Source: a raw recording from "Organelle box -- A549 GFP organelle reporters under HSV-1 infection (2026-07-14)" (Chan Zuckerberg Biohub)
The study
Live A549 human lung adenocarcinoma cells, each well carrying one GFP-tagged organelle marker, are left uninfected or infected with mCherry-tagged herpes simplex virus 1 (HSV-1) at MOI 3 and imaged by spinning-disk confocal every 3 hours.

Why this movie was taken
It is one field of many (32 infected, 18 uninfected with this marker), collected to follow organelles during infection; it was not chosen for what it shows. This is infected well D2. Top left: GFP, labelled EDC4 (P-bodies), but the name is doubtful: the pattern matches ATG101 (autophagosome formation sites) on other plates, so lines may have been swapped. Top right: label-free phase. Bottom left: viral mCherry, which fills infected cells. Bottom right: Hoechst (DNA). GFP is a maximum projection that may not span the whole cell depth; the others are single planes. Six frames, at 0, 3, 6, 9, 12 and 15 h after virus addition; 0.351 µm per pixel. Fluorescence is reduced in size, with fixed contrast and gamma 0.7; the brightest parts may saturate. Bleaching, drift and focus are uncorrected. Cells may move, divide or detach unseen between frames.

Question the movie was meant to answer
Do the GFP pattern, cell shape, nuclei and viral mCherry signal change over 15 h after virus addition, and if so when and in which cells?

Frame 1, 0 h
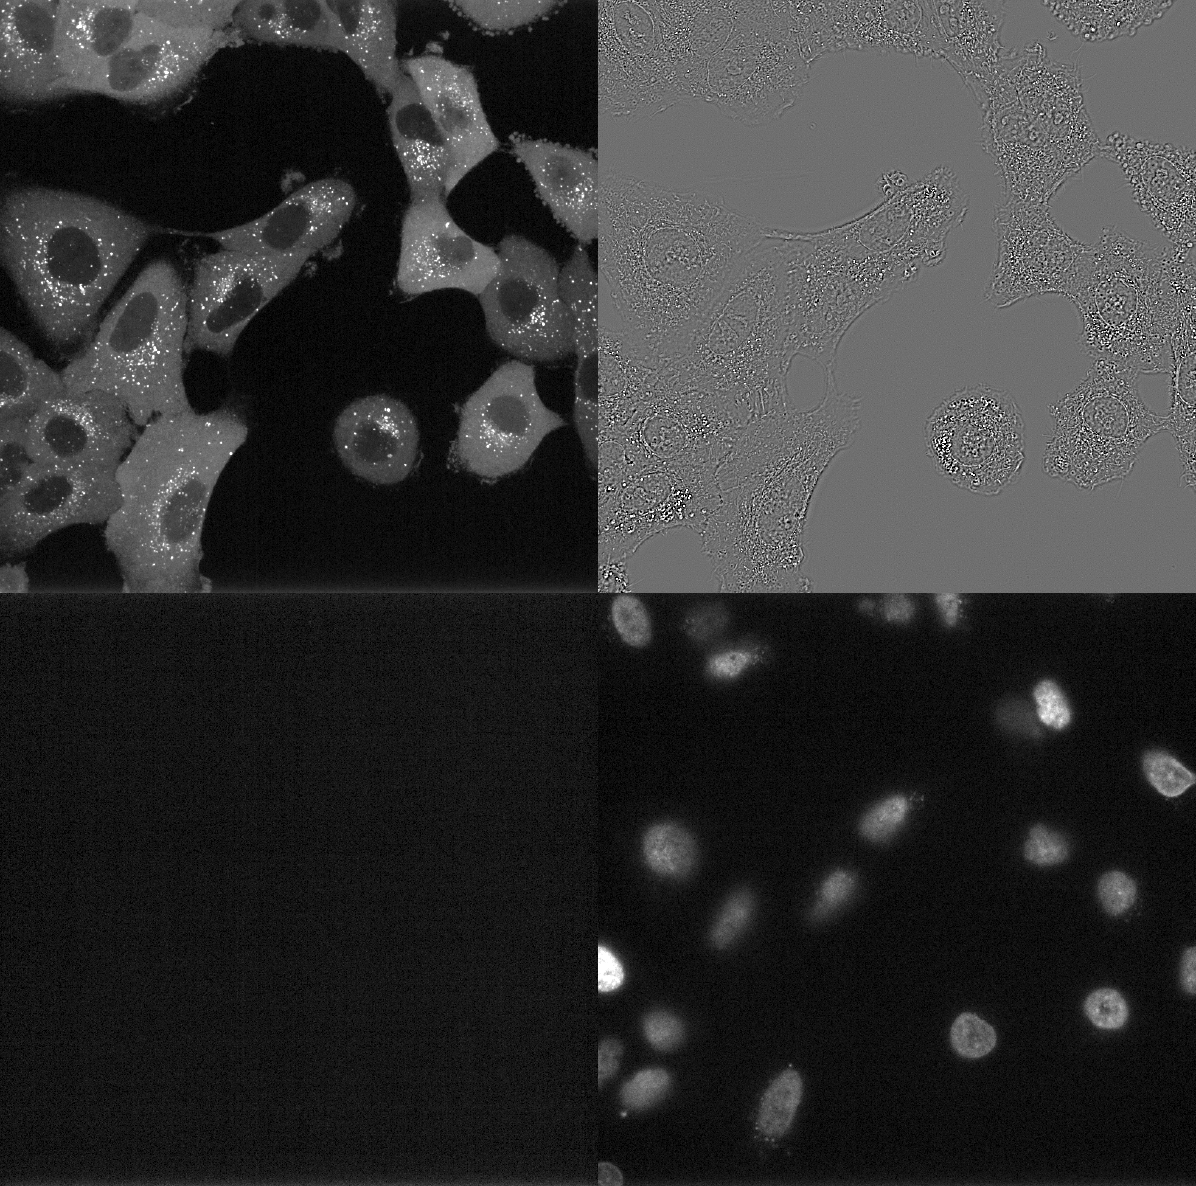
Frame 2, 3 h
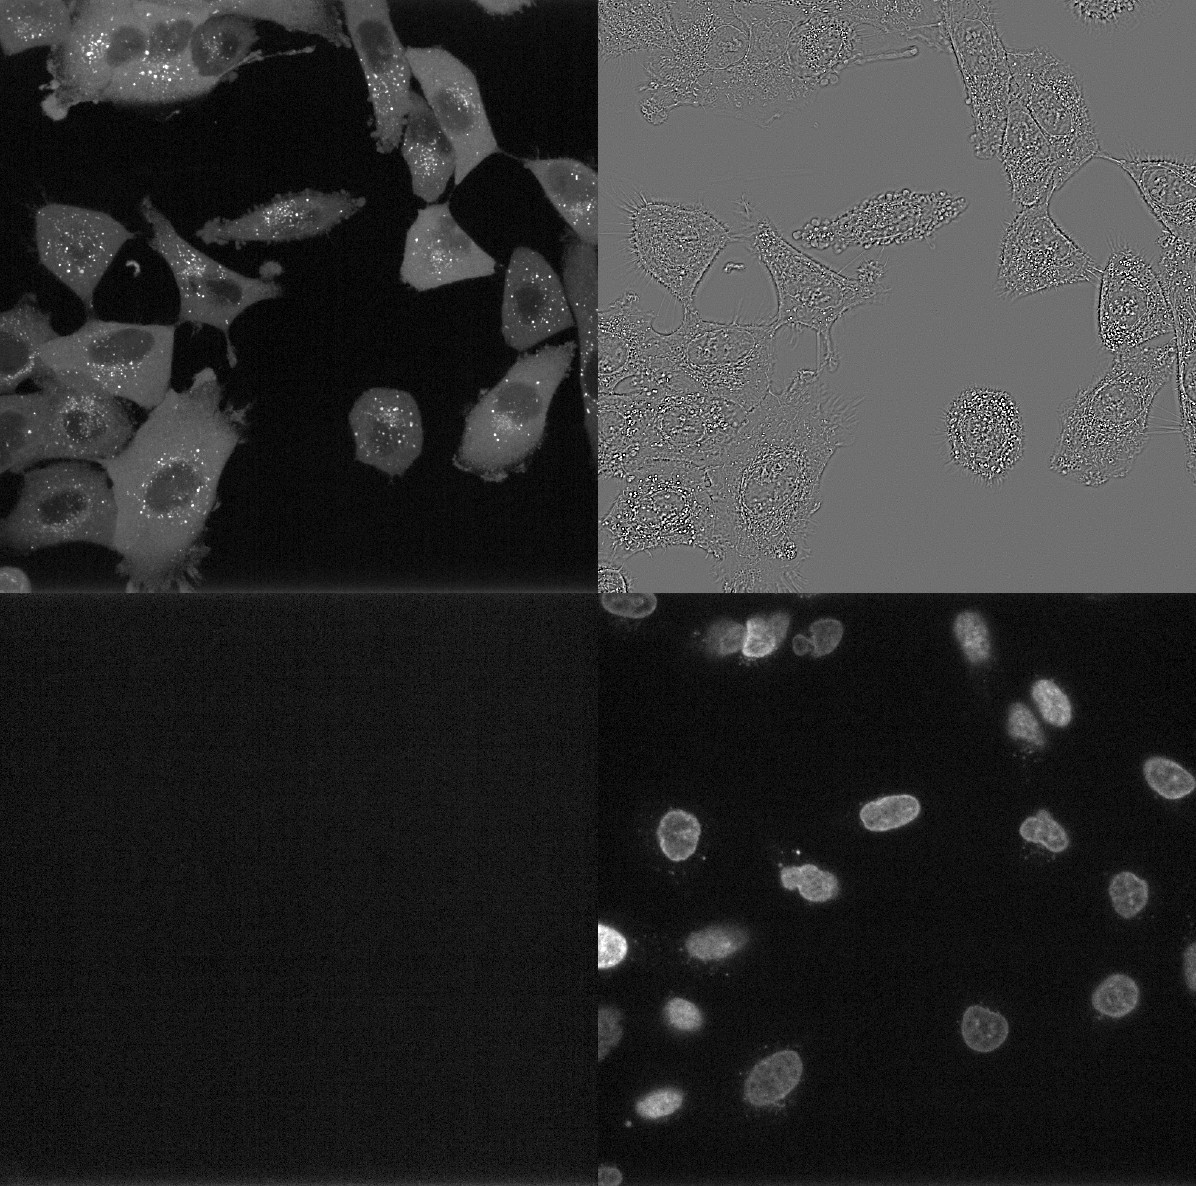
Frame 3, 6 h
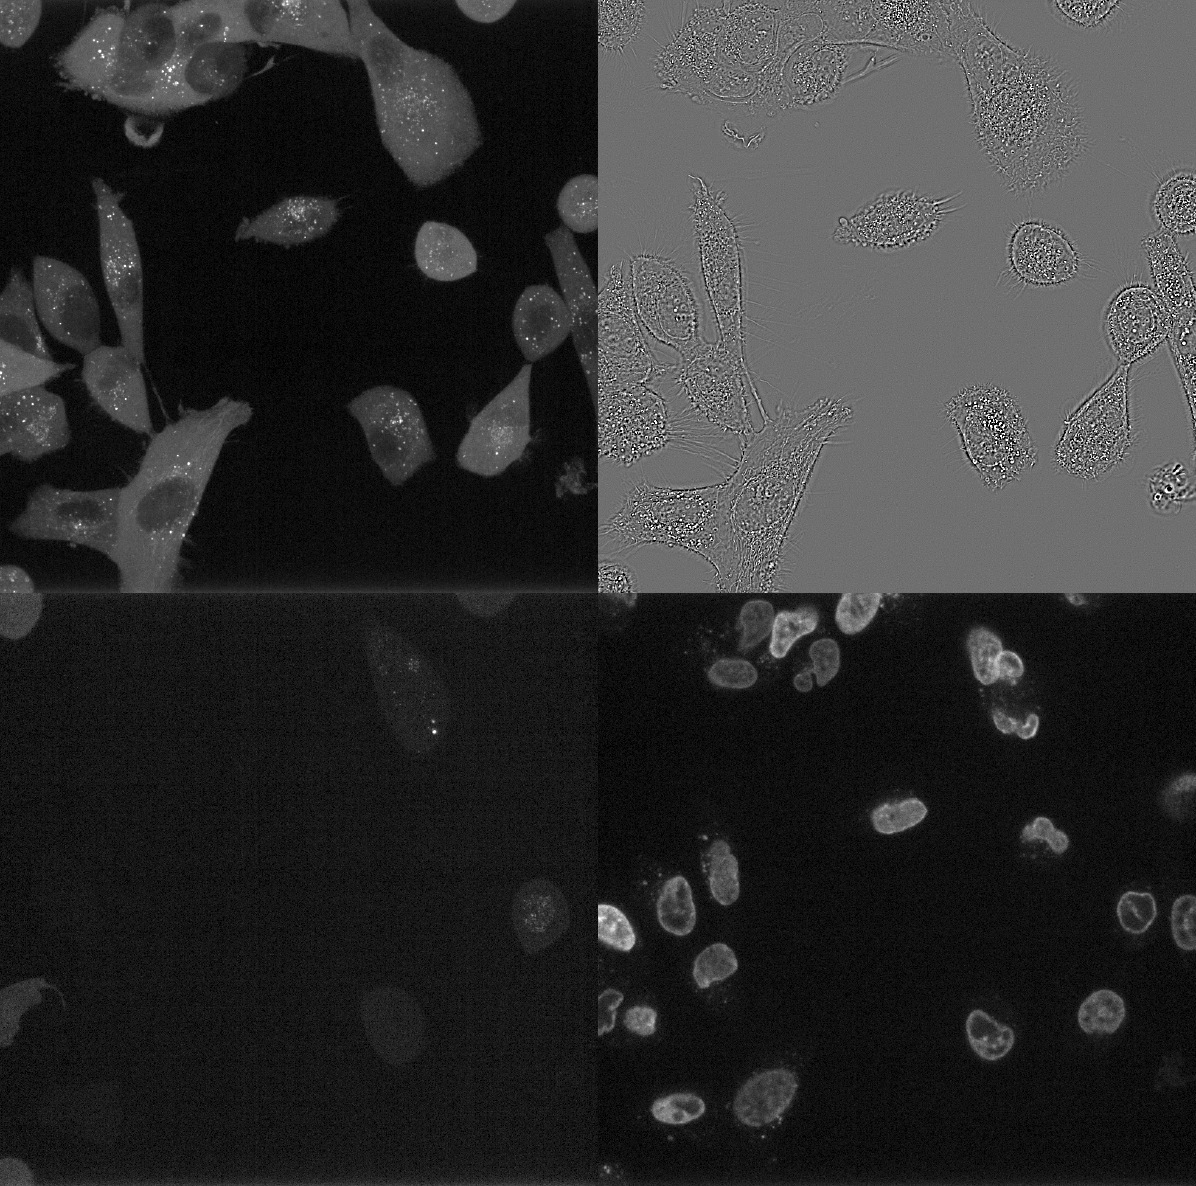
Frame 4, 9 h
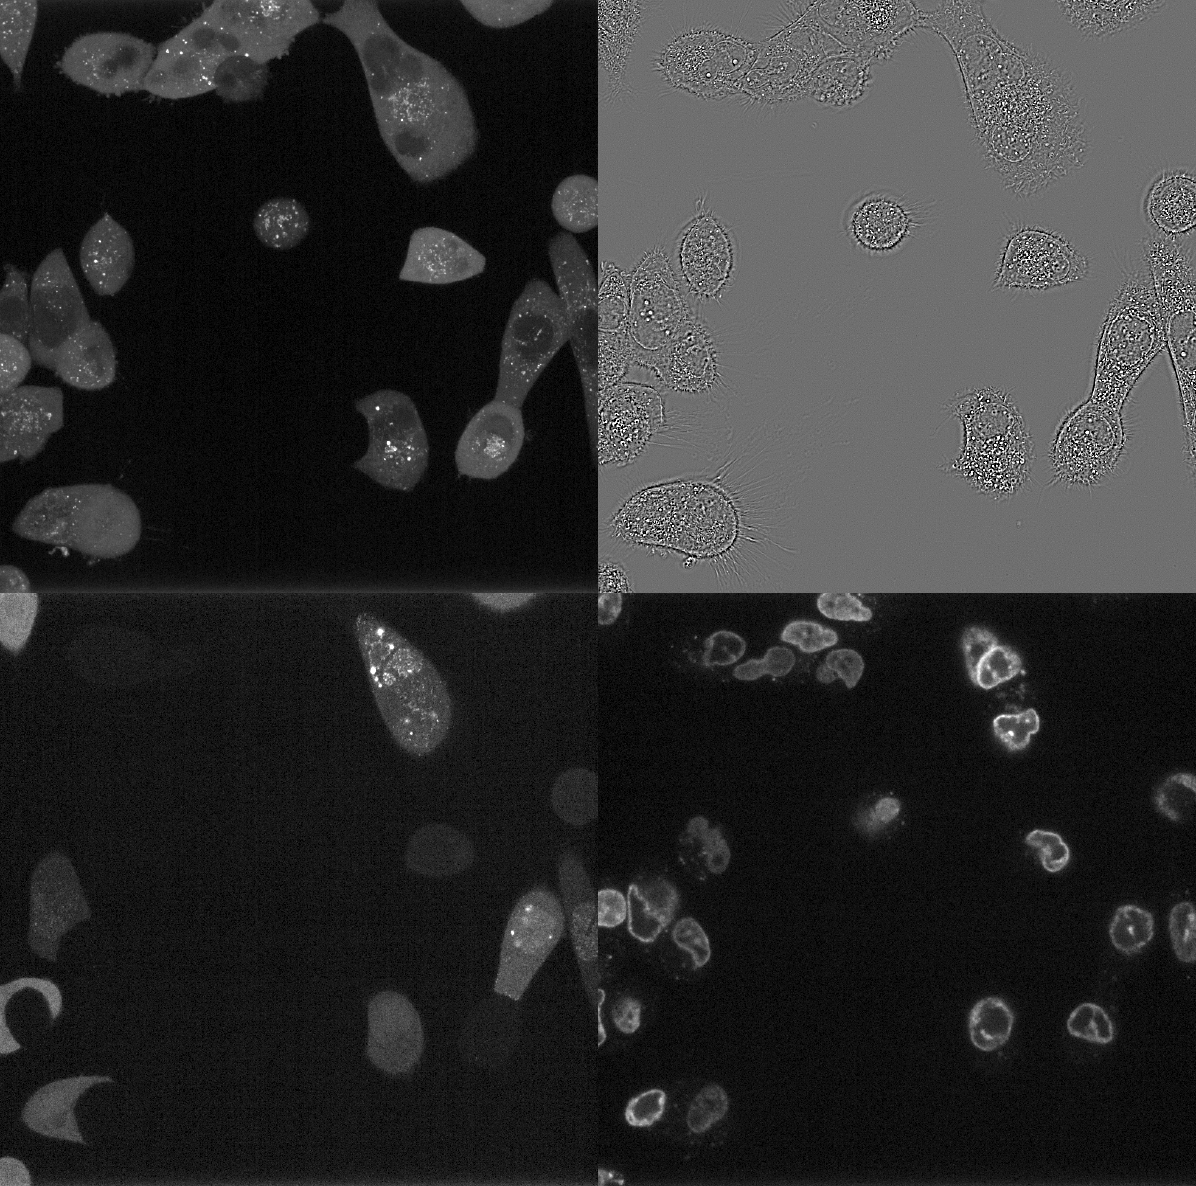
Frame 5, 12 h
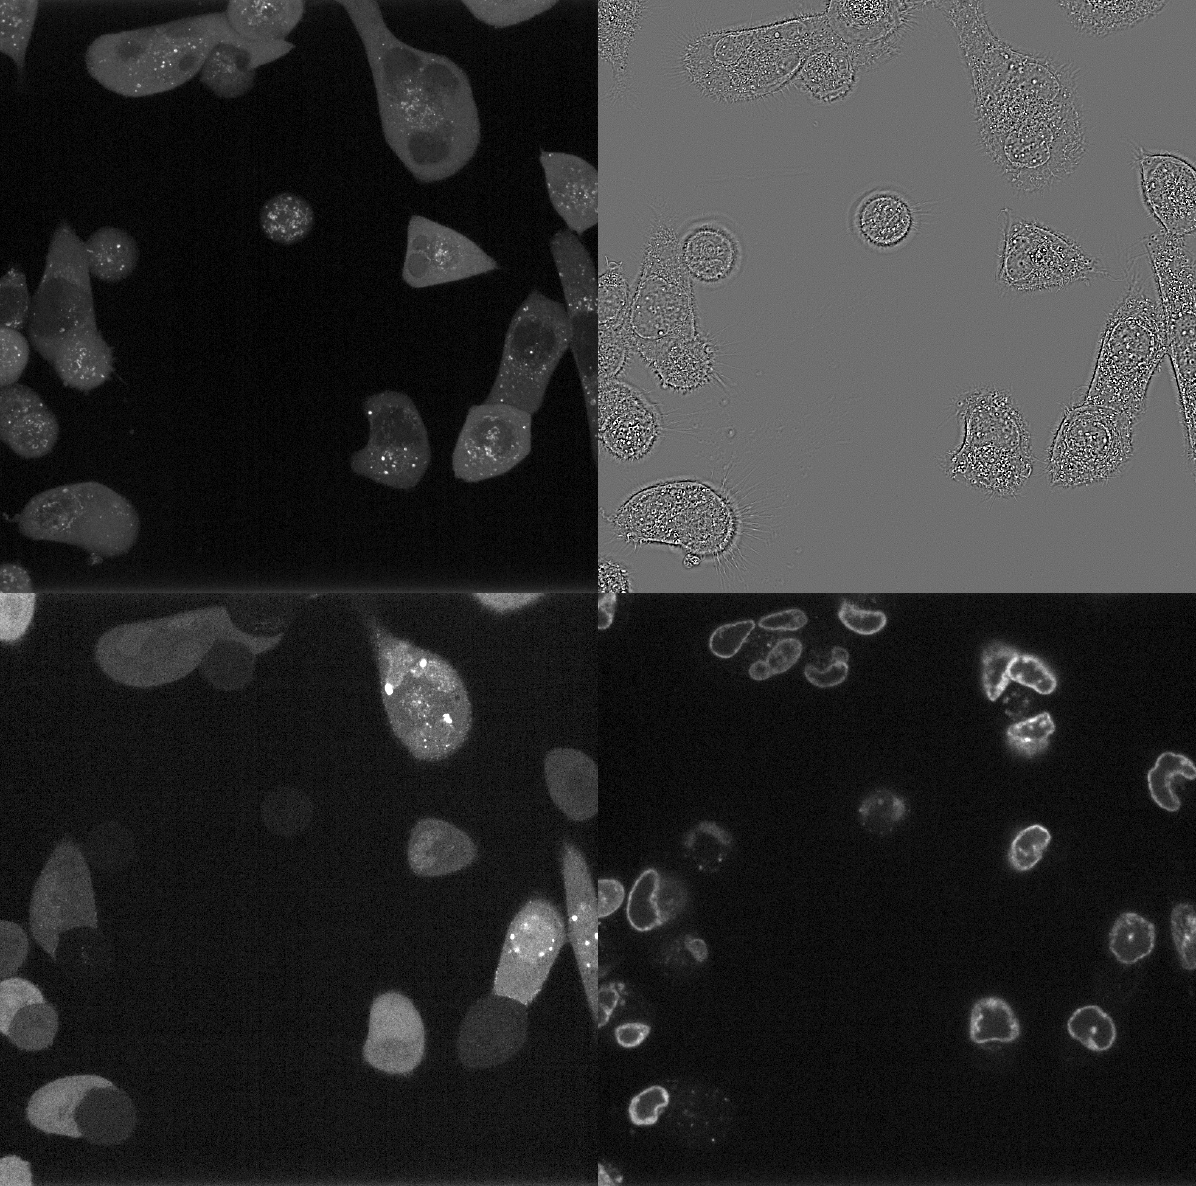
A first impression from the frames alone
Three neighbours apparently merge by 6 h, before strong reporter expression, and unequal GFP evens out. Seen: at 3 h the cells have borders and unequal diffuse GFP. By 6 h three nuclei lie in one borderless, nearly even cytoplasm that is only weakly mCherry-positive, and the state persists to 15 h. Known: glycoproteins made after infection can drive fusion, although extensive fusion is unusual for wild-type HSV-1. Inference: fusion at or before 6 h is early if it depends on newly made glycoproteins. Fusion from without by incoming virions, or a fusion-prone strain, is an alternative. Multinucleate cells also occur in an uninfected well, so the cause is open.

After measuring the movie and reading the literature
Three infected cells appear to fuse by 6 h
In one herpes-infected lung-cell field, three neighbouring cells that are separate at 3 hours look like a single three-nucleus cell from 6 to 15 hours; four later mergers, one of them only probable, were seen across the four infected fields opened and none was recognised in two uninfected fields, but what causes them was not tested.

The cause of this event is untested: there was no inhibitor, no strain information and no blinded contact count. What can be seen is a merger. At 3 h three A549 cells are divided by phase lines and dark GFP seams, with one nucleus each. At 6 h they form one outline without a seam, and three nuclei share it to 15 h. Its area is 0.89 of the three outlines together.

The second half of the observation, that GFP evens out, did not hold up. The border step disappears, but spread within the merged cell (IQR/median 0.35, 0.16, 0.11 and 0.33 at 6, 9, 12 and 15 h) is not consistently below that of the single cells (0.22, 0.25, 0.06). Its median at 6 h, 158, lies below all three starting values (195-268), and summed GFP falls to 0.73. Simple mixing predicts neither. Changes in thickness or degradation could produce this, and GFP is a maximum projection that could hide a seam between stacked cells. Phase and mCherry are single planes and also show one body, which argues against projection alone. Frames are 3 h apart, so identity across the gap is inferred.

Across four infected fields I counted five mergers, one only probable: one at 3-6 h, two at 6-9 h, one at 9-12 h and one at 12-15 h. None was recognised in two uninfected fields, which hold multinucleate cells from the start. Scoring was by eye and infected fields were examined more closely, so this is not a rate comparison. Only one of the five shows cytoplasmic mixing by measurement: in D2_8, mCherry of 43 and about 260 at 12 h became 172 and 186 at 15 h, although one 12 h point already read 116. Mixing tests in two others were uninformative or went against equalisation.

Fusion from within, by newly made viral glycoproteins, is the best-supported explanation (about 62%). The merged cell has weak mCherry at 6 h, about 8% of its 15 h level, and at most five of 21 nuclei read higher then. Weak reporter signal therefore does not mean no viral protein. Fusion from without fits less well, because the published ANG path example appears at 30-45 min at MOI 50 and four of five mergers here come after 6 h. A fusion-prone variant is undecided.

The record does not mention fusion. The nearest paper opened, PMC5962101, describes fusion as rare in HSV-1 infection and drug-inducible in Vero cells, scored fixed at 12-18 h. Limited natural fusion is also in print. What remains is one early live example in A549, a new case of a known kind.

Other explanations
1. Fusion from without by incoming virions (about 13%). Against: cells separate at 3 h; in PMC1779275 ANG path fused CHO-nectin-2 cells from 30-45 min at MOI 50, and 4 of 5 mergers here come after 6 h. A delayed event is not excluded, and that paper's virus and cells differ.
2. Misidentified cells across a 3 h gap (about 10%). For: GFP median and sum do not match mixing, and A runs off the top of the frame. Against: outline area 0.89 of the sum, three nuclei, an isolated cluster.
3. Spontaneous fusion or other uninfected multinucleation (about 8%). For: multinucleate cells exist in the uninfected fields at 0 h. Against: 0 new border losses recognised in 2 fields to frame 7.
4. Overlap or projection artefact (about 7%). GFP is a maximum projection and could hide a seam between stacked cells. Against: phase and mCherry are single planes and also show one body for four frames.
A syncytial variant in the stock would be a viral genotype behind explanation 1 or the main one, not a separate route. Many touching infected cells keep sharp mCherry steps, which argues against an extensively syncytial virus, but those contacts were not counted. Undecided.

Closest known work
Nearest: PMC5962101 (opened, passages). Vero cells, HSV-1 KOS, 17 or F at MOI 0.5-3, fusion scored at 12-18 h; it says fusion rarely occurs in HSV-1 infections and that salubrinal induces it. Same: HSV-1 fusion at MOI 3 within 12 h. Differs: drug-induced, Vero, fixed cells.
PMC1779275 (opened, passages): ANG path fusion from without at 30-45 min, strong at 3 h with cycloheximide, MOI 50, CHO-nectin-2.
PMC10675736 (opened, passages): isolate HB94 fuses strongly, HN19 only a small portion of membranes; syncytia assay in Vero, MOI 0.01, 24 h, fixed.
PMC2453120 (opened, passages): says HSV can spread by limited amounts of virus-induced fusion; gB/gK mutants fuse extensively, seen at 48 h.
PMC13556964 (opened, passages): review of syncytium-forming HSV-1.
PMC10892784 and PMC12499918 (abstracts only): hyperfusogenic ANG gB; evolution of syncytial variants.
What is left as new: a live, frame-by-frame example in A549 with one merger by 6 h. The search covered open papers only, mostly by abstract.

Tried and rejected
Global thresholding of GFP and mCherry failed because touching cells or background joined; hand-drawn outlines replaced it. GFP mixing and mass balance in the three-cell merger came out against simple mixing (median 158, sum x0.73, spread back to 0.33 at 15 h). A Hoechst rim index gave 0.58, 0.82 and 0.79 at 6 h around the merged nuclei, but touching nuclei were joined, one nucleus was split and control values overlap (0.13-1.55), so no claim rests on it. Sampling points for the main field's unfused pair, and two of four D2_8 points at 15 h, fell outside cells; the unfused border is by eye. Contacts that stayed unfused were not counted. All 32 and 18 fields could not be opened.

